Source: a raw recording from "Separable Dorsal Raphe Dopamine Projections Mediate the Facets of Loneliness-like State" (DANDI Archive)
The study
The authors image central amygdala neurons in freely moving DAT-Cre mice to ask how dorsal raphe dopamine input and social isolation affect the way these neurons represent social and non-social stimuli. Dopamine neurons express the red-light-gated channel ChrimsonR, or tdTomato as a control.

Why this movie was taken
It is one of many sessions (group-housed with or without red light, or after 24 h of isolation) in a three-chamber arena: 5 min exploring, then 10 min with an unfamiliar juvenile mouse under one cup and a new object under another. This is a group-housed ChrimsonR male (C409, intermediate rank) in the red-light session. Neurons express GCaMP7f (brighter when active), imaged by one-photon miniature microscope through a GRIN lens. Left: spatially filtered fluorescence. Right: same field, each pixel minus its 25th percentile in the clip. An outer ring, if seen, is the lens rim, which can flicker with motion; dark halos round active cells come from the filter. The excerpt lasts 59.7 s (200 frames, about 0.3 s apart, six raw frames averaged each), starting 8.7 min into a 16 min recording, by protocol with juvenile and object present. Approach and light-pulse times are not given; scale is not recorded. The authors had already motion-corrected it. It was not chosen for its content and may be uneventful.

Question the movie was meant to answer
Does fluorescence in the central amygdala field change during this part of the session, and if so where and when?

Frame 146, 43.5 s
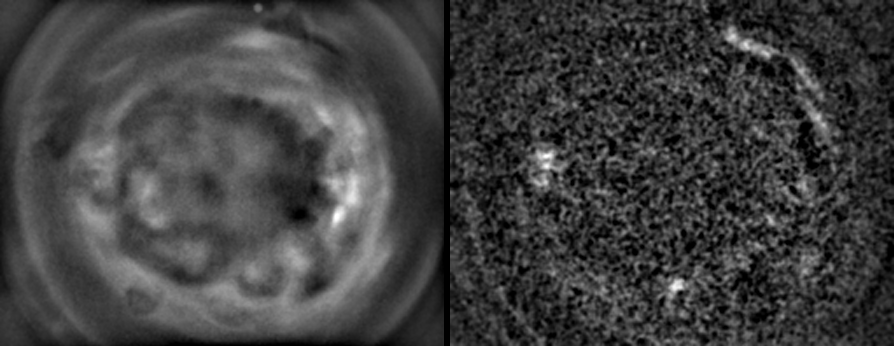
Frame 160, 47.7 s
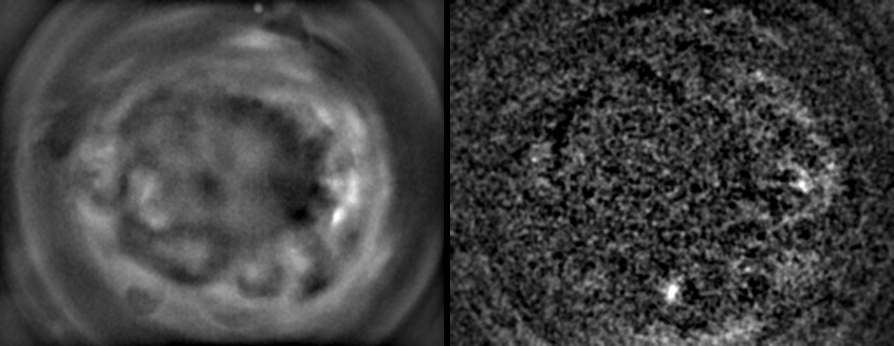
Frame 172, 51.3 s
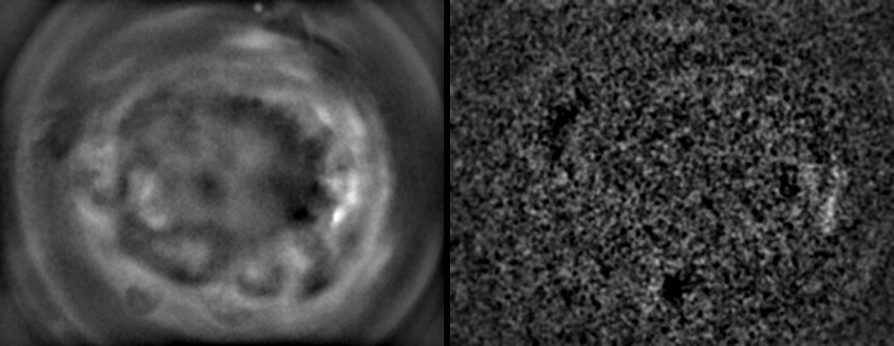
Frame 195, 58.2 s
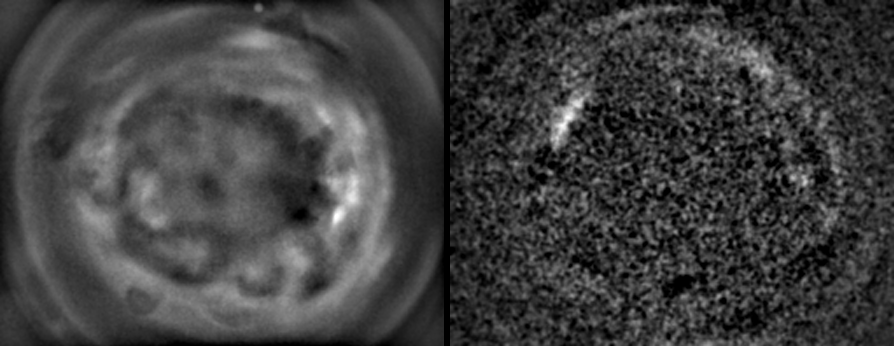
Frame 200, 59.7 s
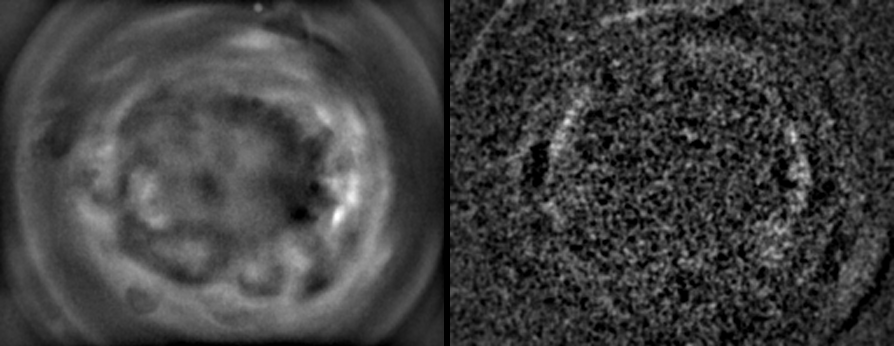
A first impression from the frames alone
A source held up for about 13 s switches off within about 0.6 s and goes well below its own quiet level for several seconds. Seen: the lower-margin site is bright at 34.8 s, maximal near 39 to 40 s, still raised at 47.7 s, below its lower-quartile reference by 48.0 s and darkest at 49.2 s. It recovers by about 53.4 s, is dark again near 54.3 s and returns by about 57 s. Dark and bright phases occupy nearly the same footprint, and the surrounding tissue barely moves at the drop. Established: GCaMP transients normally rise fast and decay slowly, so a slow climb and abrupt loss is the reverse. Inference: a tonically active central amygdala neuron could leave a long active state and be strongly inhibited, with slow recovery. A vessel whose blood content or calibre changes, or a very local focus change, would also give a bright-then-dark course and may explain the abruptness better.

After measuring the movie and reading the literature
Neuron-like spot may be passing blood cells
A small spot in a mouse's amygdala that looked like a nerve cell staying on and then suddenly going silent is more likely a narrow blood vessel whose contents changed, because in another recording of the same mouse its flicker travels along it in one direction, although no vessel marker was available to prove it.

Two limits come first. Nothing in the dataset labels vessels or blood, so the cause proposed here is untested. And the main supporting test, one-way travel of the flicker, is significant in only 1 of the 2 sessions of this mouse, and not in the one with the event.

The event is real, and single. A compact site at the lower margin stayed bright from about 35 s, peaked at 40.2 s, lost 11.8 raw units in one 0.3 s frame at 48.0 s, reached 11.4 below its lower-quartile level at 49.2 s and recovered with a time constant near 4.4 s. It is the largest one-step drop in this field, and shift, blur and field-wide components do not explain it. None of 5 other movies shows such an isolated lasting drop.

Its details fit one silenced nerve cell poorly. When dark, the site is a narrow cleft between flanks that barely change. The upper-right side falls in frame 160 while the lower-left is at its brightest; the lower-left falls one frame later. At the matched site in the isolated session, without red light, frame-to-frame sd is 2.59 (control maximum 1.28), and the lower-left follows the upper-right by 0.3 s (correlation 0.62, against -0.08 in reverse, p about 0.002). In the main movie the same direction appears but p is 0.087, or 0.24 with another pair. Of 24 other sources, 2 pass the same test and 1 peaks off zero lag, though none is as asymmetric as this site in the isolated session.

Inference: a small vessel, bright when nearly free of red cells and dark when filled, about 65%; a clear interval ended by a refill front, about 40%. A neuron stays at about 15%, because published jGCaMP7f decay (277 ms in one preparation) is not slow enough to exclude it. Debris, wall movement or local focus remain possible.

Handling of the raw data matters. Averaging six frames blurs the front to one-frame precision and could alias the flicker, even its apparent direction. The authors' band-pass filter can sharpen a groove and makes absolute darkness unreliable. The percentile baseline makes 'below quiet level' depend on a 60 s excerpt. None of these would create the drop, which is local and in the left panel.

The paper does not report this in passages read; non-neuronal objects were excluded by hand. Nearest opened is CNMF-E, naming vessels as microendoscope background. What is left is one site, chiefly a caution.

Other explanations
1. Tonically active CeA neuron abruptly inhibited (first reader), about 15%. For: compact site, red-light session, CeA cells can be inhibited by this input ex vivo; jGCaMP7f half-decay of 277 ms for a light-off response in one preparation is within about a factor of two of the fitted half-time, so speed alone does not exclude it; main-movie flicker is not significantly directional. Against: dark front crossing the site, directional and symmetric flicker in the isolated session, 3 of 3 timed transients here decaying over 3-6 s. Light timing was not given, so light locking is untested; trains came every 1 s.
2. Drifting cell, debris or fluid in the cleft, or vessel-wall movement, about 10%. Could give an abrupt change and moving front; less readily the same one-way flicker in a later or earlier session. Not excluded.
3. Local focus or motion, about 8%. For: 5 field PCs account for 63% of the slow level, possibly chance with one event; the rim rises with the plateau. Against: PCs explain 6-8% of frame-to-frame change and leave -10 of the drop; flanks barely change.
4. Processing or display artefact, about 2%. The drop is in the left panel, not only the baseline-subtracted one, with flat neighbours.

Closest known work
Nearest: PMC5871355 (CNMF-E; opened, passages), which names haemodynamics of blood vessels as a background source in microendoscopic data. What is left as new is only this one site: small, neuron-like, with an abrupt darkening and (in one session) travelling flicker.
PMC12119086 (opened, passages): apparent GFP changes correlate with vessel size, blood as time-varying occluder; cortex, two-photon, vessel diameter rather than travelling content.
PMC12340613 (opened, passages): awake capillaries stop and resume flow; oxygen-probe readout in cortex.
PMC4775210 (opened, passages): wide range of capillary red-cell flow and haematocrit; different readout.
PMC6327063 (search abstract only): miniature microscope with dedicated haemoglobin and speckle channels.
PMC10060165 (opened, passages): jGCaMP7f kinetics only.

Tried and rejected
Lateral shift and shift-plus-blur (R2 0.015 of the step map). Field-PC regression (much slow level, not the drop). Splice (none). Indicator decay alone as disproof of a neuron: rejected, fitted tau 0.15-0.3 s is not safely faster than published jGCaMP7f. Max-drop-to-range over tiles: not discriminating, noise-dominated. Jitter alone as proof: rejected (rec_16122107 source sd 1.39). Step scan: rec_16122103 has comparable drops (-12.3 at 51.3 s), read as motion. Between-ends lag with adaptive ends on ten sources: mixed, one lagged exception (rec_16122107 y118 x226). Fixed-box repeat on 24 sources: 2 of 24 pass, 1 peaking off zero lag. Main-movie direction: not significant. Kymograph: suggestive only.

